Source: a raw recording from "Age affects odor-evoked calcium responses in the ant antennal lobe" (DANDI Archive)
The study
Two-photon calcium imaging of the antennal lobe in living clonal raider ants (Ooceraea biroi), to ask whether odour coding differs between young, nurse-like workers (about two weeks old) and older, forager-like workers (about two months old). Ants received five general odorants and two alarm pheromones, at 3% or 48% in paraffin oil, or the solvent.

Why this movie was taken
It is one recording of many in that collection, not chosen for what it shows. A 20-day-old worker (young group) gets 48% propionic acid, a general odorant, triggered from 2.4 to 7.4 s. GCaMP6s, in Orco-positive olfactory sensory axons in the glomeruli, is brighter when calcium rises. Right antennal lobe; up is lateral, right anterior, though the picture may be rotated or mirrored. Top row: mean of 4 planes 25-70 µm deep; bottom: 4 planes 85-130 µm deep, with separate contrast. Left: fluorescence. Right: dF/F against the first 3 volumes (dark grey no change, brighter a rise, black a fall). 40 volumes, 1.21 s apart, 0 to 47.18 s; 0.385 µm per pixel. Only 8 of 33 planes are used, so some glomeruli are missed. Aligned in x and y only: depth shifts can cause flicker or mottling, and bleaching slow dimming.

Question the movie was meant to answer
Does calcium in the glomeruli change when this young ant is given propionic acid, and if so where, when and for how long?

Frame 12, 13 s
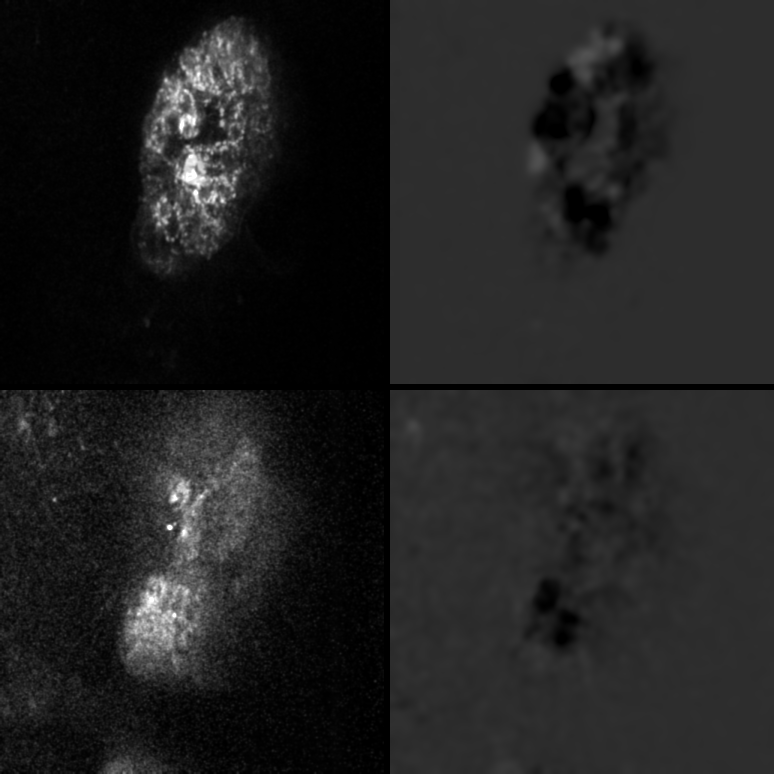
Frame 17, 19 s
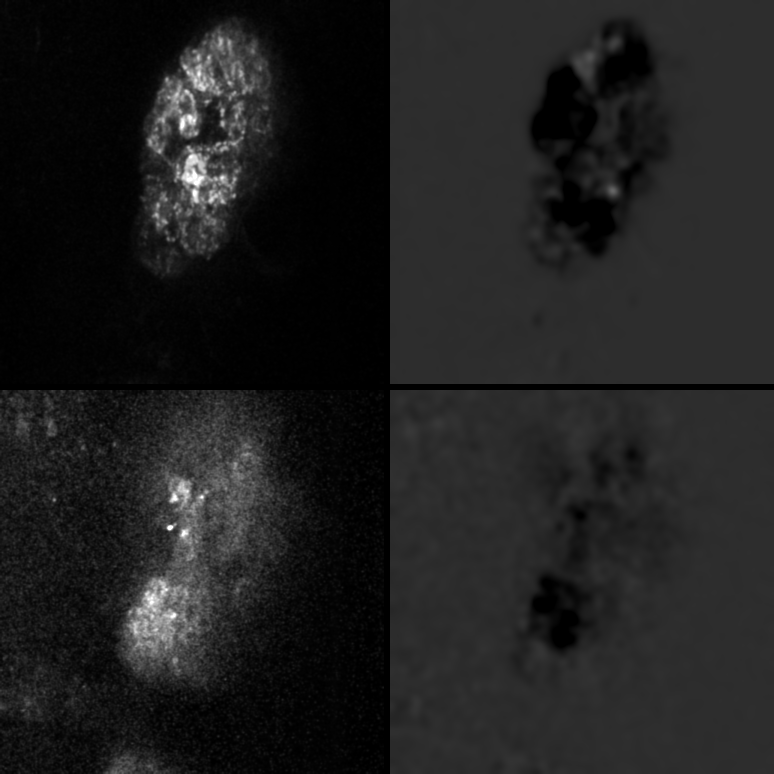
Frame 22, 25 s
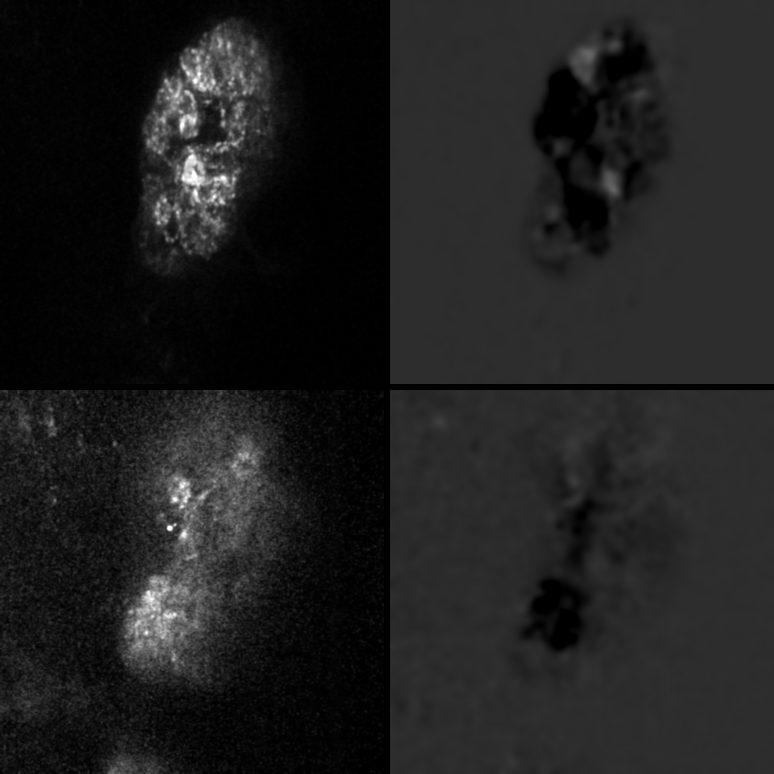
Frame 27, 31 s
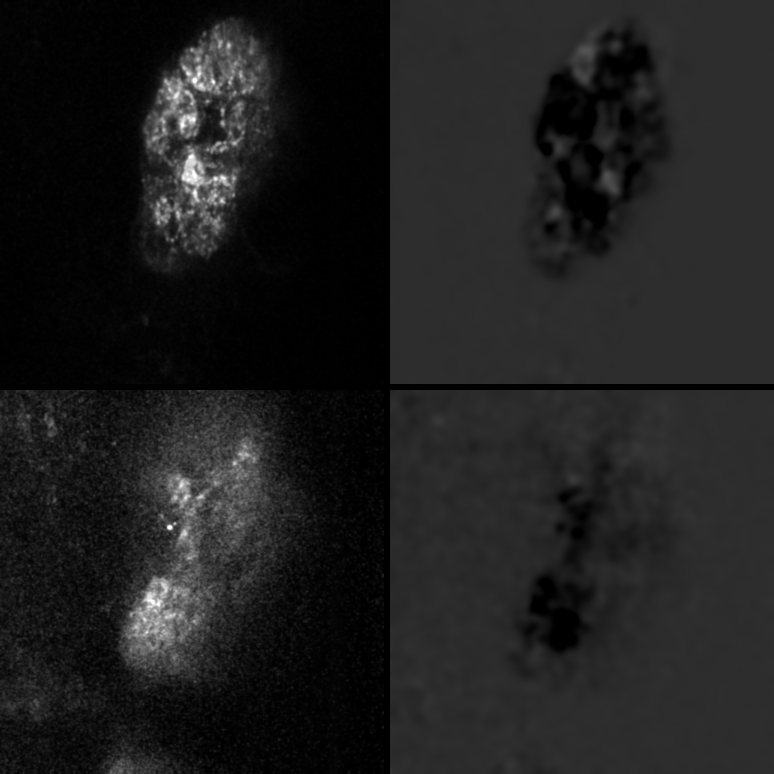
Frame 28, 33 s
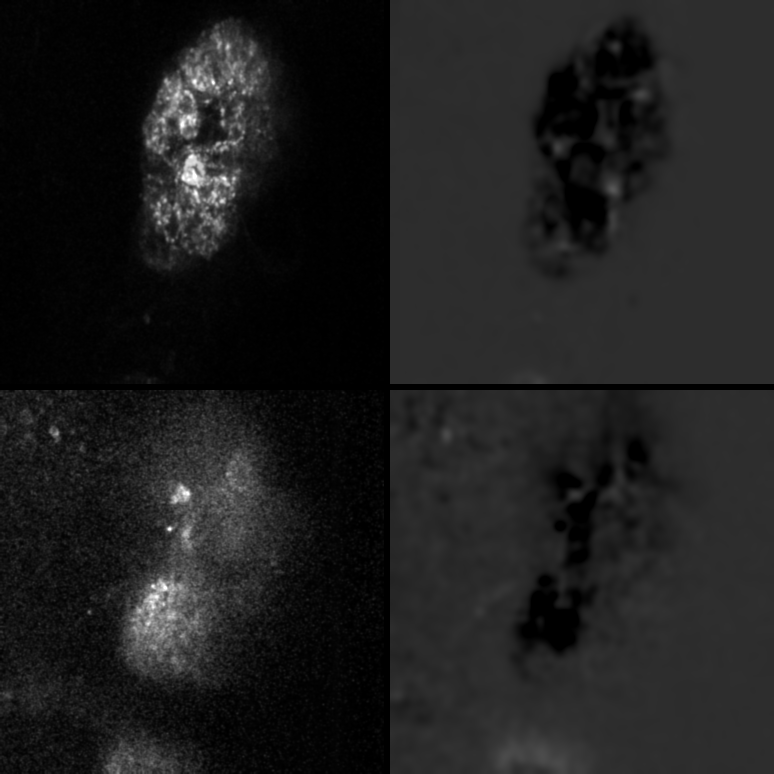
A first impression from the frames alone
Compact, deep loss that outlasts the odour by more than 20 s, in terminals the alarm pheromone reportedly excites. Seen: a sharply bounded group dims from 8 s, reaches about 62-65% of baseline at 20-25 s and is easing before the 33 s jump, with its fine arrangement largely kept. The notes say a second acid trial repeats it and that these terminals brighten with alarm pheromone in the same ant. Inference: the same axons may be driven up by one odour and down by another, through suppressed spontaneous firing or GABAergic presynaptic inhibition. A 35-40% fall would require substantial resting calcium. Movement reproducible from trial to trial competes.

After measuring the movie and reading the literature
Acid vapour slowly dims an ant's smell terminals
In one young clonal raider ant given strong propionic acid twice, the same cluster of smell-nerve endings slowly lost roughly 35-50% of its calcium-sensor glow both times, reaching its lowest point more than ten seconds after the odour ended; whether the acid vapour itself, rather than the puff of air or a slow shift of the brain, is the cause has not been tested.

No solvent trial, calcium-insensitive label or full depth stack is available here, so the cause of what follows is untested.

What is seen is solid in one ant. In 2 of 2 propionic acid trials the same posterolateral group slowly dims: its dorsal part reaches 0.58 of baseline at 19 s in the first trial and 0.64 at about 23 s in the repeat, more than ten seconds after trigger-off, then partly or largely recovers. The loss maps agree at r=0.66, best at zero displacement. The group below it recovers little. Broad losses of the same kind occur in 4 of 4 acid trials in three ants, with 4-8 compact components each, against one in the same ant's alarm trial and none in an old ant given weak ethylpyrazine; that last comparison is unmatched in age and dose.

Several results weaken a simple odour reading. The group was already falling 1.2-1.6% per second before odour could act, though it then fell two to three times faster. The alarm trial contains a compact loss just as deep at another place. Some edge regions lose their texture, as movement would make them.

Could the processing have made it? Partly. Each panel averages 4 planes 15 um apart, aligned only sideways, so a slow depth shift could dim structures selectively, and a falling first-three-volume baseline exaggerates the loss by a few percent. Against this as the whole story, loss regions keep their pattern at roughly half contrast while unchanged pixels in the same planes keep theirs, and deeper planes do not brighten.

The claim that alarm pheromone excites these same terminals shrinks to one patch in one ant: up 39% with 4-methyl-3-heptanone, down about 25% in both acid trials, confirmed after local realignment. The darkest core responds weakly to the pheromone, and lobe-wide the two maps are unrelated.

I favour suppression of ongoing activity (about 50%) over repeatable movement (about 27%). Receptor silencing, presynaptic inhibition and slow clearance of acid vapour are inferences that these movies cannot separate.

The source paper already reports a very small negative deflection to propionic acid in G2 and G3 of young ants, glomeruli chosen for alarm responses, and its maximum-projected maps favour rises. In Drosophila, propanoic acid causes negative responses in some glomeruli, and two-way responses in one sensory neuron type are established. What is left as new is the size, slowness and extent in these few movies: a new case of a known kind.

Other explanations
1. Repeatable depth movement or slow tissue deformation: about 27%. For: drift before odour arrival, an equally deep compact loss in the alarm trial that also keeps texture at first (r 0.93 falling to 0.72), incomplete recovery in B, texture-losing peripheral components, a real movement at 33-36 s, and planes 15 um apart. The alarm example also means preserved texture does not prove calcium. Against: unchanged pixels keep texture, local displacement in the group is at most 0.5 px in main (1.5 px in the repeat), the central glomerulus is steady, the 33 s incremental displacement map has r=-0.16 with the loss map (but the 36 s frame has 0.33, still containing earlier loss), and no deeper gain.

2. Acid-induced acidification dimming GCaMP or silencing axons: about 13%. For: all 4 acid trials, slow, outlasting the odour. Against: patchy, with a rising neighbour (1.17 and 1.25). Vapour reaches antennae, not the imaged axons (inference). No pH measurement; pH sensitivity of GCaMP is general knowledge.

3. Air puff or solvent effect rather than acid: about 7%. The alarm trial had the same delivery and no loss at this site (1 trial), but solvent itself was not seen.

4. Bleaching as main cause: about 3%. It can explain 10-15% slow dimming and perhaps part of the early drift, not A's recovery.

GABAergic presynaptic inhibition and receptor-level silencing are both inside the leading reading and cannot be separated here.

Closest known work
Nearest: PMC11265976 (opened, excerpts): same species, age, odour and dataset; very small negative deflection in G2/G3. Left as new: size, slow course and extent, in these movies only.

PMC5960692 (opened, excerpts), Drosophila: 'Acetic acid (AceA) and propanoic acid (ProA) induced negative responses in some glomeruli during the stimulus', sometimes followed by positive off responses, in a passage on ORNs and PNs. Same odour and sign; differs in species, dose (1:200) and timing (during the stimulus).

PMC5676773 (opened, excerpts): inhibitory odours close constitutively open receptors; one fly OSN type can be excited by one odour and inhibited by another. Same two-way principle; other odours and methods.

PMC6957311 (opened, excerpts): chloride imaging in fly OSNs; acetic acid gives strong chloride increase at the antennal tip without significant calcium response. Differs in sensor, species and site.

Not opened, abstract only: PMC4994068 (presynaptic GABA receptors in fly OSNs). Opened but only an abstract exists there: PMC13733831 (spontaneous OSN calcium activity in clonal raider ant pupae; not adults). PMC10334690, a guessed id for the group's earlier paper, was not available.

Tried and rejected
Darkest core as the alarm-excited site: not supported.
Frame duplication and saturation: rejected.
In-plane shift: rejected by local shift search.
33-36 s movement as template: the 33 s increment does not match (r=-0.16); the cumulative 33 s map does (0.64), but it contains the earlier loss, so neither settles the depth question.
Texture preservation as proof of calcium: given up, because the alarm trial's compact loss and, in the two other acid ants, weaker r (0.5-0.8 in several components) make it only partial evidence.
Loss components found by their own dimming are selection-biased: counts are compared across movies, but their depths are not used as independent evidence.

